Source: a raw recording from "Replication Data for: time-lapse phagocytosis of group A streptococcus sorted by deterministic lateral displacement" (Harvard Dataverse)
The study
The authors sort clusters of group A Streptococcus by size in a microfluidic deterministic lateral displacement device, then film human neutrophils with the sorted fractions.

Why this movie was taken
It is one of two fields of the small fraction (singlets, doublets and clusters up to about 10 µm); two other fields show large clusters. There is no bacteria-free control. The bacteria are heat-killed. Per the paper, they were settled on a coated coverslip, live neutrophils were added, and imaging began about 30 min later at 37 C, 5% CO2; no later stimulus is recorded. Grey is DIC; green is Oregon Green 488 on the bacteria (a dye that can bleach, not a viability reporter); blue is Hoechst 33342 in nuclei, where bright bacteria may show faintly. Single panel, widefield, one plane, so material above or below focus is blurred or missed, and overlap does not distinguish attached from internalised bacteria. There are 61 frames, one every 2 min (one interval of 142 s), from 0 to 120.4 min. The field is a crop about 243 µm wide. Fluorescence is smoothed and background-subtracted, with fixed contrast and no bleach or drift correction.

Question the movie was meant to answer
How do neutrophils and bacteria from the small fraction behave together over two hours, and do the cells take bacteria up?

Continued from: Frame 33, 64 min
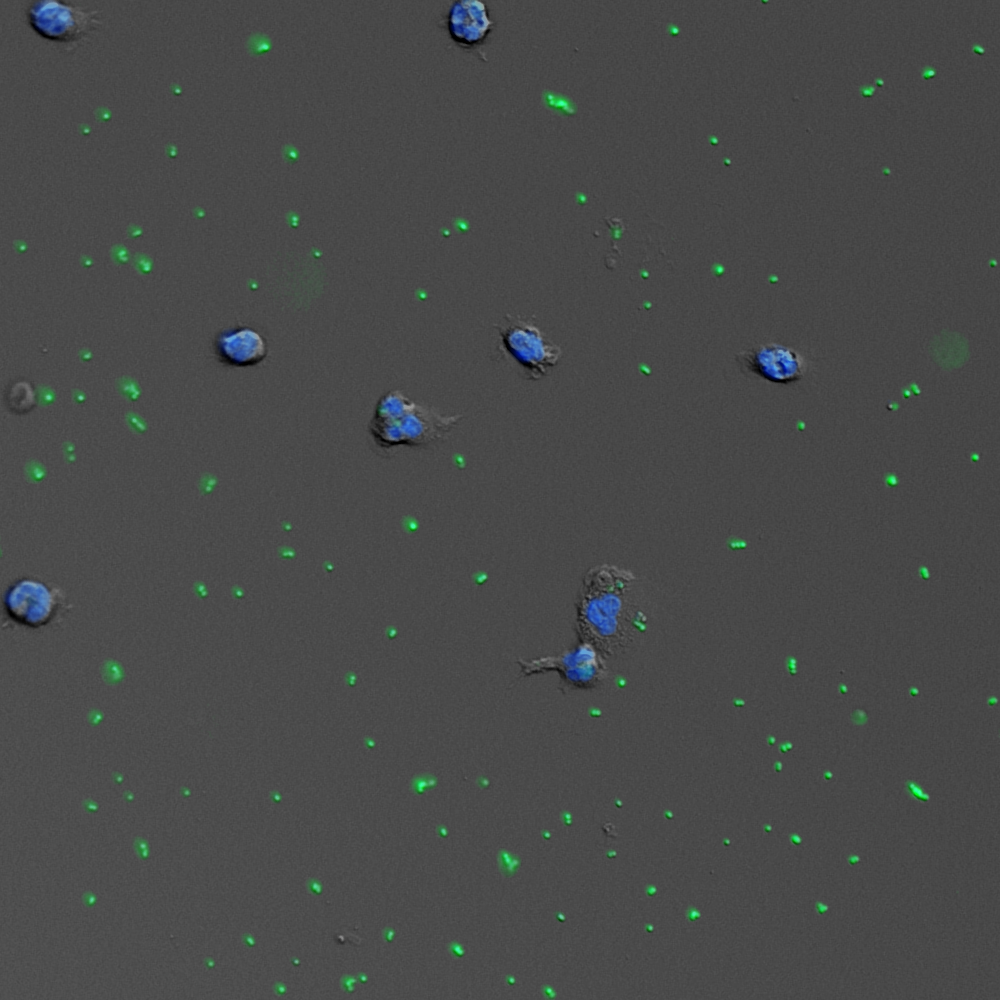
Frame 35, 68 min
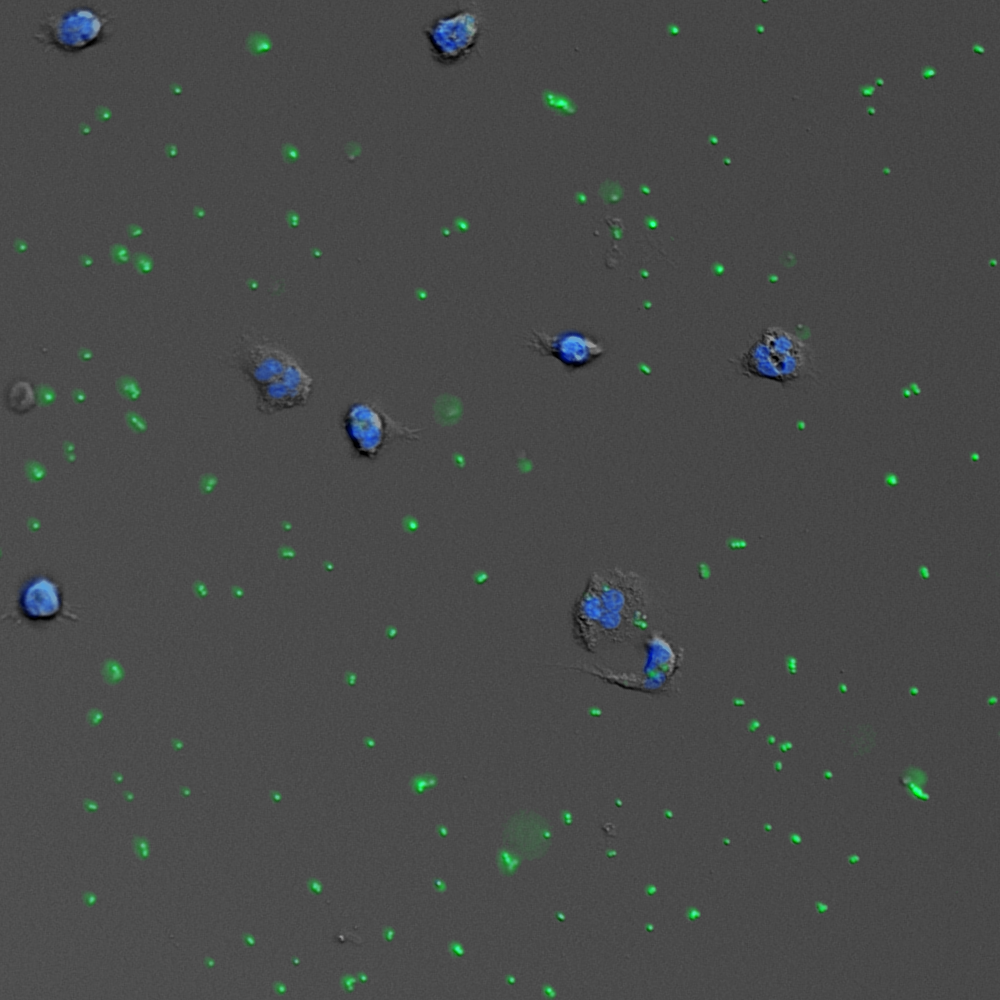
The late-activated cell makes the clearest new capture. At 66 min it is squeezed against the large spread cell, one nuclear lobe in front and one in its tail. Over the next 2 min it advances about 15 µm across a bacterium that had stayed beside it on the glass. By 68 min that spot is empty and bacterial signal lies beside the nucleus, while a long tail lags. This fits phagocytosis, although the cell already carried bacteria.

The cargo-bearing central cell contracts and shifts about 9 µm, yet its signal stays over the nucleus, supporting firm retention. Its partner rounds, then moves off with fibres trailing. The round cell to their left spreads from 66 min without visible uptake, so rounding was again reversible.

The right cell re-expands around dark vacuoles that lack bacterial signal, probably macropinosomes. The bright cluster at the large cell's trailing margin, part of it cargo that the cell moved there earlier, holds its place as that cell reshapes, so it is probably held by the margin or the glass. New bacteria keep landing.

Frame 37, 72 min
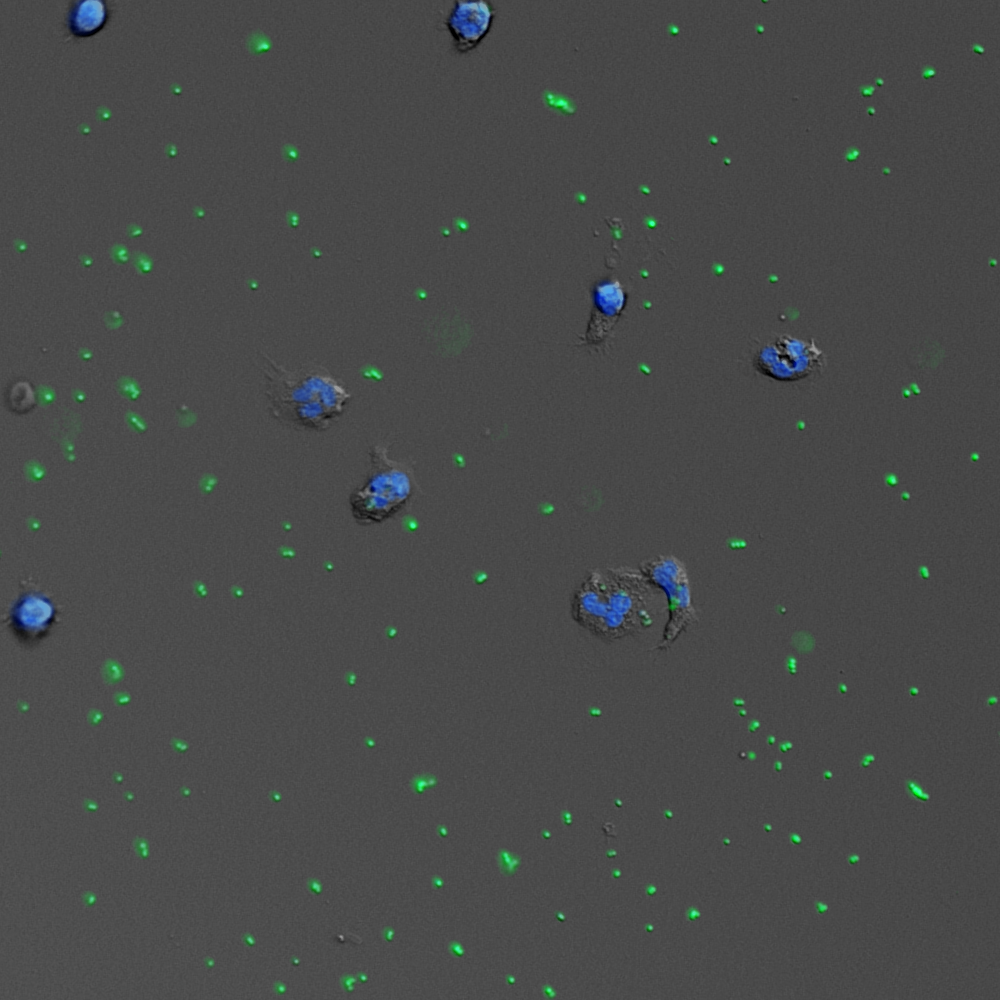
The late-activated cell takes bacteria from its neighbour. It turns along the large cell's flank and advances about 20 µm in 4 min, its long tail pulling in as the rear apparently detaches. At 70 min it presses against the bright cluster at the large cell's margin. By 72 min about two thirds of that cluster's signal is gone and only dim granules remain, while the late-activated cell's own signal has risen by a similar amount, in bright spots on the side that faced the cluster. The cargo was therefore accessible at the neighbour's edge, either bound outside or held in a loose margin, and could be pulled away by a moving cell. The new signal stays beside the nucleus, but whether it is engulfed cannot be seen.

A bacterium ahead of this cell had moved about 6 µm between 66 and 68 min and is gone by 70 min, before visible contact; it was still settling, so it probably drifted.

The cargo-bearing central cell respreads after 70 min and moves about 13 µm, signal still near its nucleus. It now lies beside a settled bacterium that remains on the glass. Its partner turns and crawls about 10 µm, also without capture. The right cell keeps its dark vacuoles, still free of bacterial signal, and bacteria keep landing.

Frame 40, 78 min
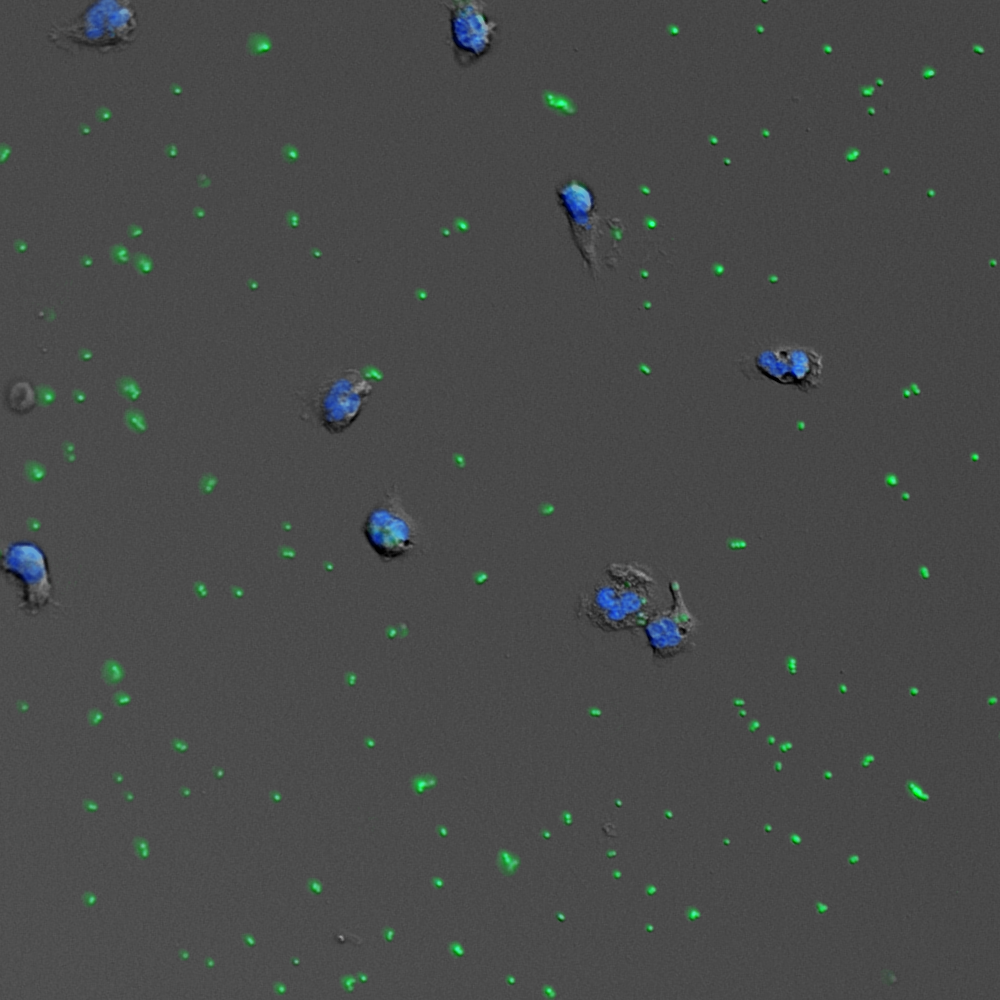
The cargo-bearing central cell makes the clearest new capture. It advances about 10 µm onto the settled bacterium beside it by 74 min, so that signal joins its own cargo, then withdraws slightly; by 78 min the glass there is bare and signal lies over the nucleus. This fits phagocytosis, although attachment remains possible.

The late-activated cell rounds, then reverses polarity, moving about 14 µm in the last 2 min. Its bacterial signal now sits in the new tail and beside it, not by the nuclear lobes. That weakens my case for secure phagosomes: some cargo may be surface-bound, though phagosomes can also lag in a stretching rear.

The central cell's former partner crawls about 25 µm, tail trailing, and covers another bacterium at 78 min, too recently to call capture. The cell to its left extends a ruffle to a cluster, which stays put. Two rounded cells, at the left edge and upper corner, polarise or spread, so they were quiescent rather than dead.

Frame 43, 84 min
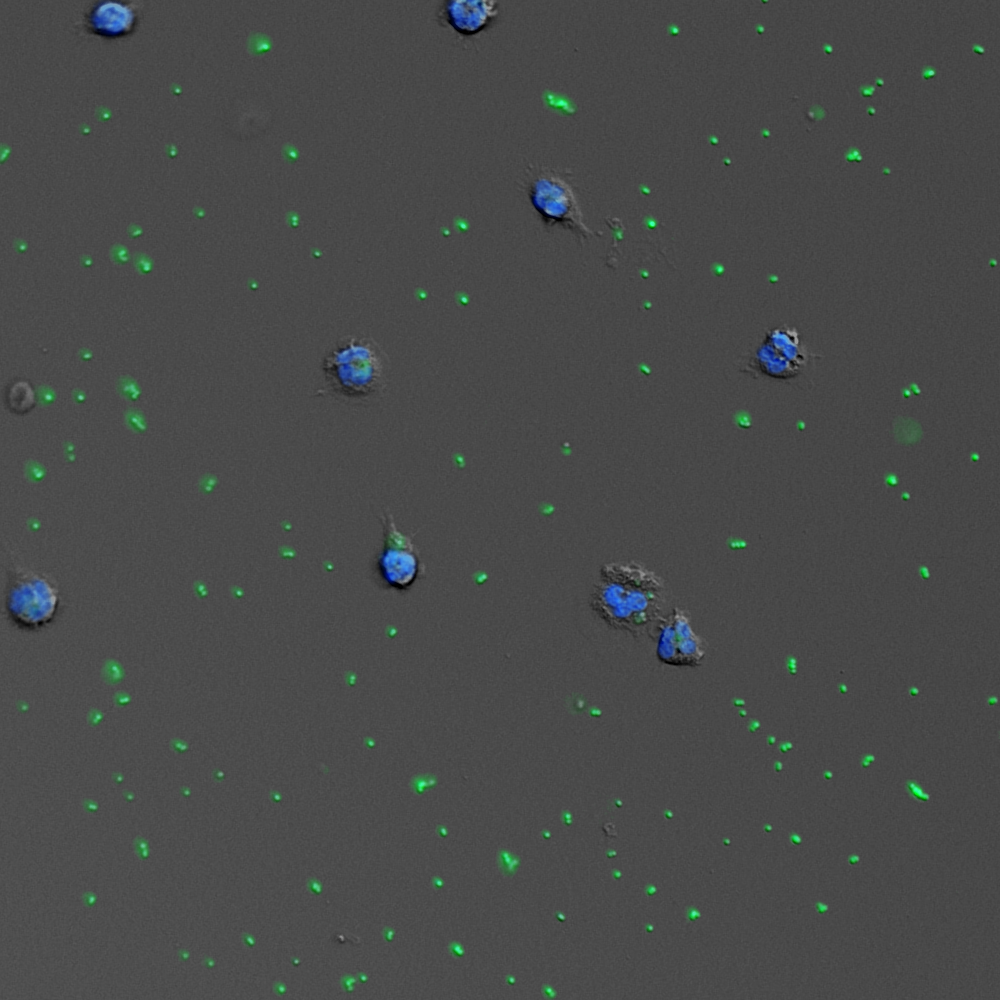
The neutrophils are consolidating recent catches. The cell that had ruffled against a cluster crawls about 8 µm over it by 80 min, then rounds. The cluster's signal now lies inside its outline beside the nucleus but has moved only a few micrometres, so engulfment is likely but not shown. The central cell's former partner advances about 15 µm by 82 min, then turns back, with bacterial signal still over its nucleus and the spot it covered at 78 min bare, making capture of that bacterium more probable. A bacterium lying on an old cell remnant, there since before this cell arrived, is passed within a few micrometres but not taken.

The late-activated cell stretches until 82 min, then retracts its tail, and its signal returns to the nuclear lobes. My surface-bound reading is thus weaker: phagosomes lagging in a stretched rear fit too, though attached bacteria could also be reeled in. In the cargo-bearing central cell, signal swings behind the nucleus as a rear forms.

The left-edge and both upper cells round again. The right cell contracts around its empty vacuoles, and bacteria keep landing.

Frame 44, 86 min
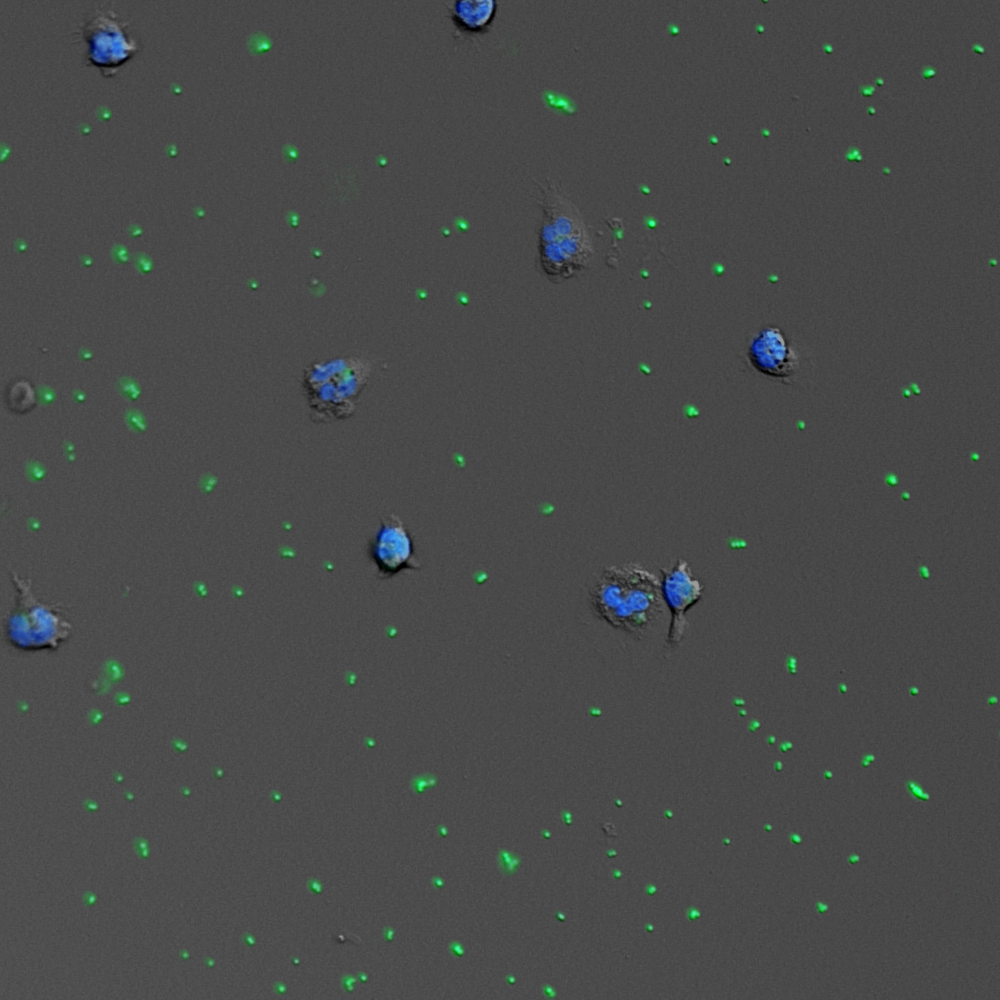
The neutrophils crawl again, and the two recent catches now look firmly held. The cell that covered the cluster respreads and shifts about 6 µm toward the left; its bacterial signal moves roughly 5-6 µm with it and sits between the nuclear lobes beside dark vacuoles. That makes capture likely and phagocytosis probable. The central cell's former partner spreads and advances about 10 µm, faint signal still among its lobes, passing the bacterium on the old remnant without taking it.

The late-activated cell slides about 12 µm along the large cell's flank, ruffled in front and tail behind, its cargo staying beside the nucleus. The cargo-bearing central cell instead draws toward its former tail, and signal spreads over the nucleus, so cargo position seems to follow cell shape.

The left-edge and upper-left cells repolarise, while the right cell rounds further. Below the right cell, a cluster that landed only by 84 min is gone at 86 min and a similar one lies about 13 µm away, without visible contact. It is probably the same cluster, still drifting before it adheres.

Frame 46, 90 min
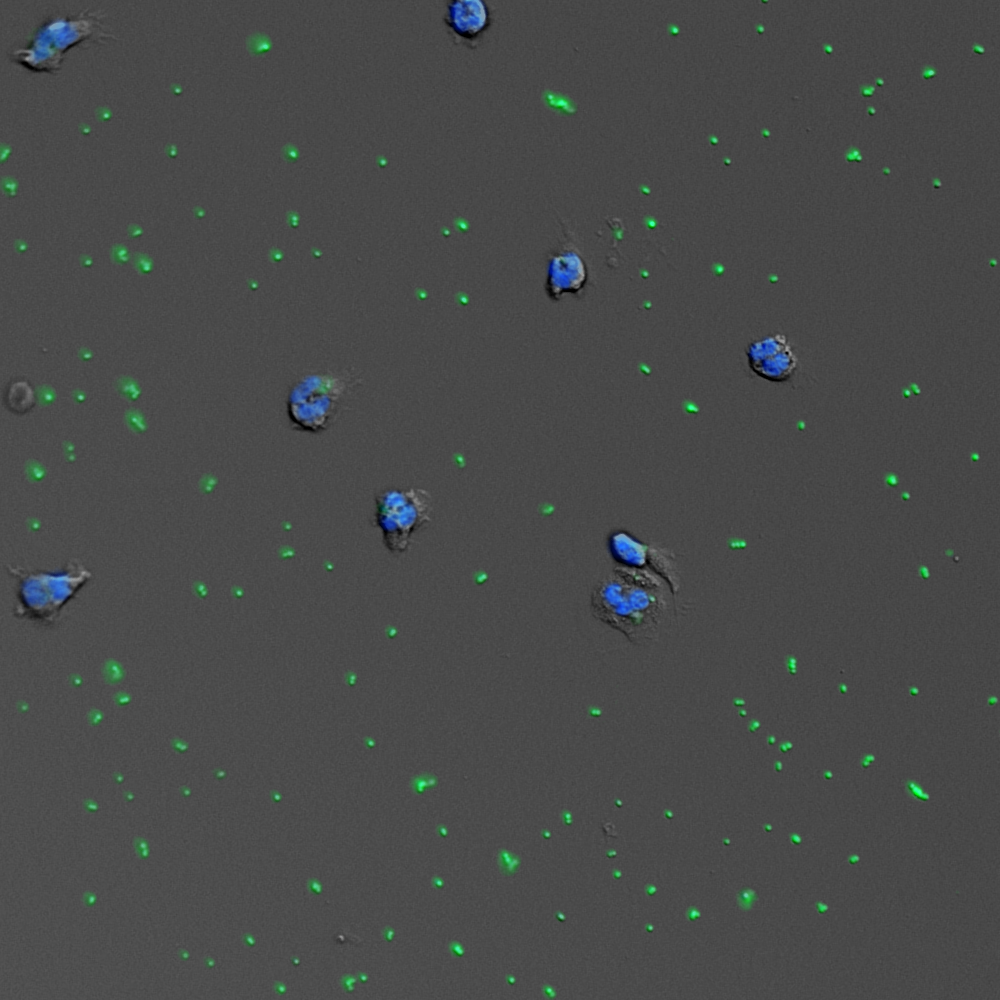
The neutrophils keep migrating and carrying bacteria, but I see no clear new capture. The late-activated cell shows the motility cycle best: it advances about 12 µm by 88 min, its rear drawn into a thin tail, then turns and slides about 10 µm around the top of the large spread cell. Its compact body leads while a broad tail curves behind, probably held by slow-releasing adhesions. Its bacterial signal lies at the junction of nucleus and tail, so cargo again lags during fast movement; this does not separate phagosomes from surface-bound bacteria.

The cell that took the cluster slides about 6 µm onward, its signal following to the rear side of the nucleus, which further supports firm retention. The cargo-bearing central cell moves about 8 µm, ruffling again by 90 min with signal beside the nucleus. Its former partner contracts, and its faint cargo becomes hard to see.

The left-edge cell rounds and respreads within 4 min, and the upper-left cell crawls off on trailing fibres. Hazy bacteria still drift in, and a few more land away from cells, so encounter probably limits capture as much as engulfment does.

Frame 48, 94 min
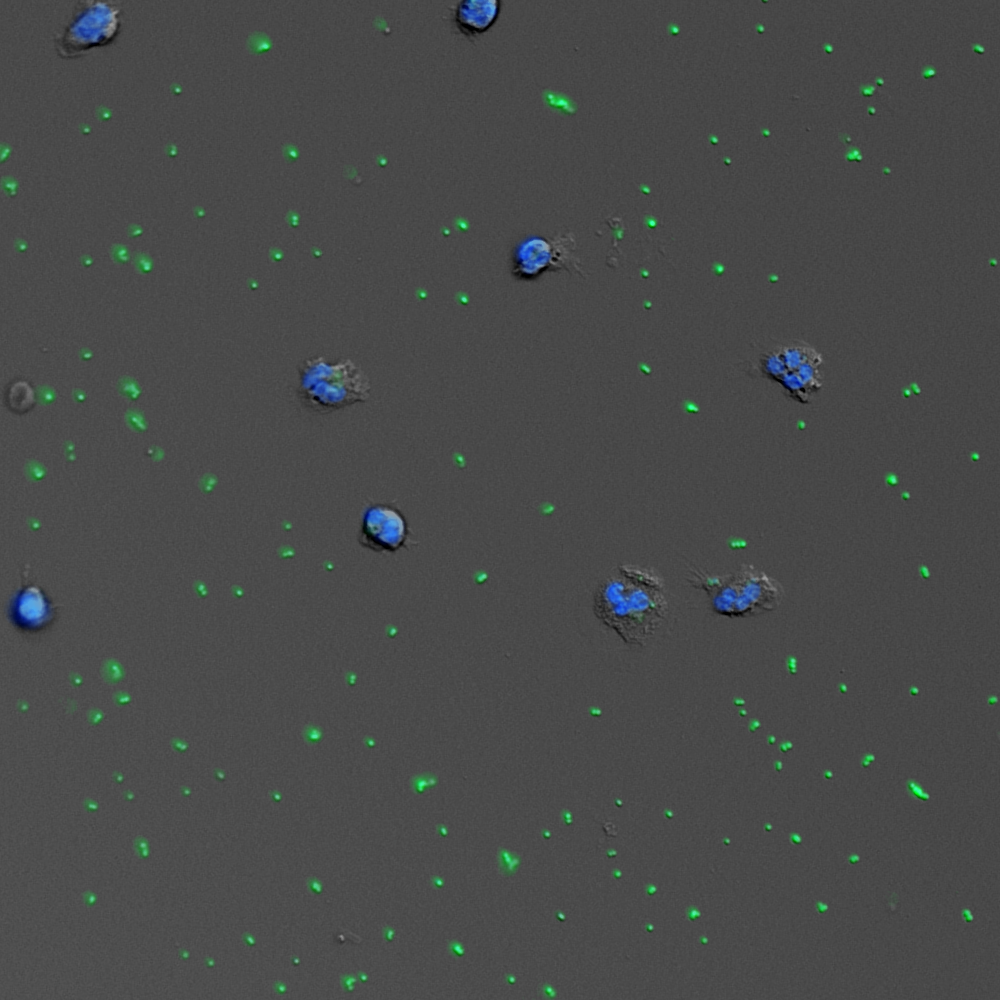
The late-activated neutrophil breaks away from the large spread cell, which suggests that their contact was a passing brush and not firm adhesion. It moves about 18 µm by 92 min, leaving a thin membrane strand between them, then another 12 µm as it spreads a ruffled front. Its bacterial signal overlaps the cell body at 92 min but lies behind the nucleus by 94 min, where retraction fibres begin. Cargo in the rear or attached to its surface would look alike. The large cell barely moves.

The central cell's former partner crawls about 9 µm, dragging a vacuolated tail. A hazy bacterium touches its front at 92 min; by 94 min the nucleus covers that spot, with faint signal over it. Capture is possible, but it could be a bacterium drifting above, or older cargo.

The cluster-bearing cell apparently reverses, ruffling where its rear had been, and keeps its signal. The cargo-bearing central cell stretches, then rounds, also retaining signal. The right cell respreads around dark vacuoles, still without bacterial signal, while the left-edge cell rounds again.

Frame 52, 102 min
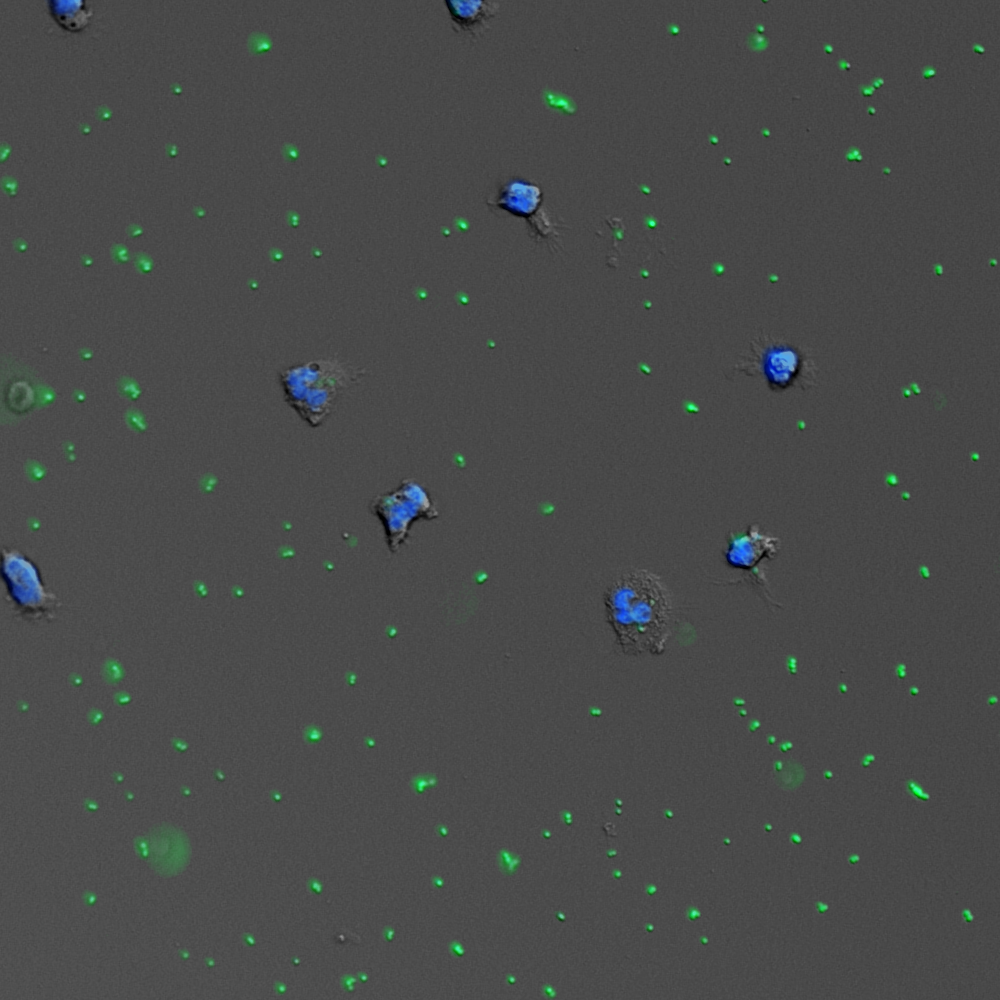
The late-activated neutrophil makes a probable new capture. It rounds by 98 min, reeling in bacterial signal that had trailed on its fibres outside the cell body at 94-96 min, so at least some cargo was probably surface-bound, though still recoverable. It then crawls about 10 µm in 2 min behind a fresh ruffle, reaching a short bacterial chain by 100 min. By 102 min the chain's separate cocci are no longer visible, and bright signal lies against the nucleus with a thin tail behind. Because the cell is still over that spot, engulfment is not yet shown.

The central cell's former partner rounds, then crawls about 14 µm without visible bacterial signal, weakening the possible capture at 94 min. The cargo-bearing central cell spreads several protrusions, its faint signal retained; the cluster-bearing cell also keeps its signal. The right cell's vacuoles disappear from view as it rounds, perhaps by shrinking or leaving focus.

Hazy bacteria still arrive and others settle, so supply continues.

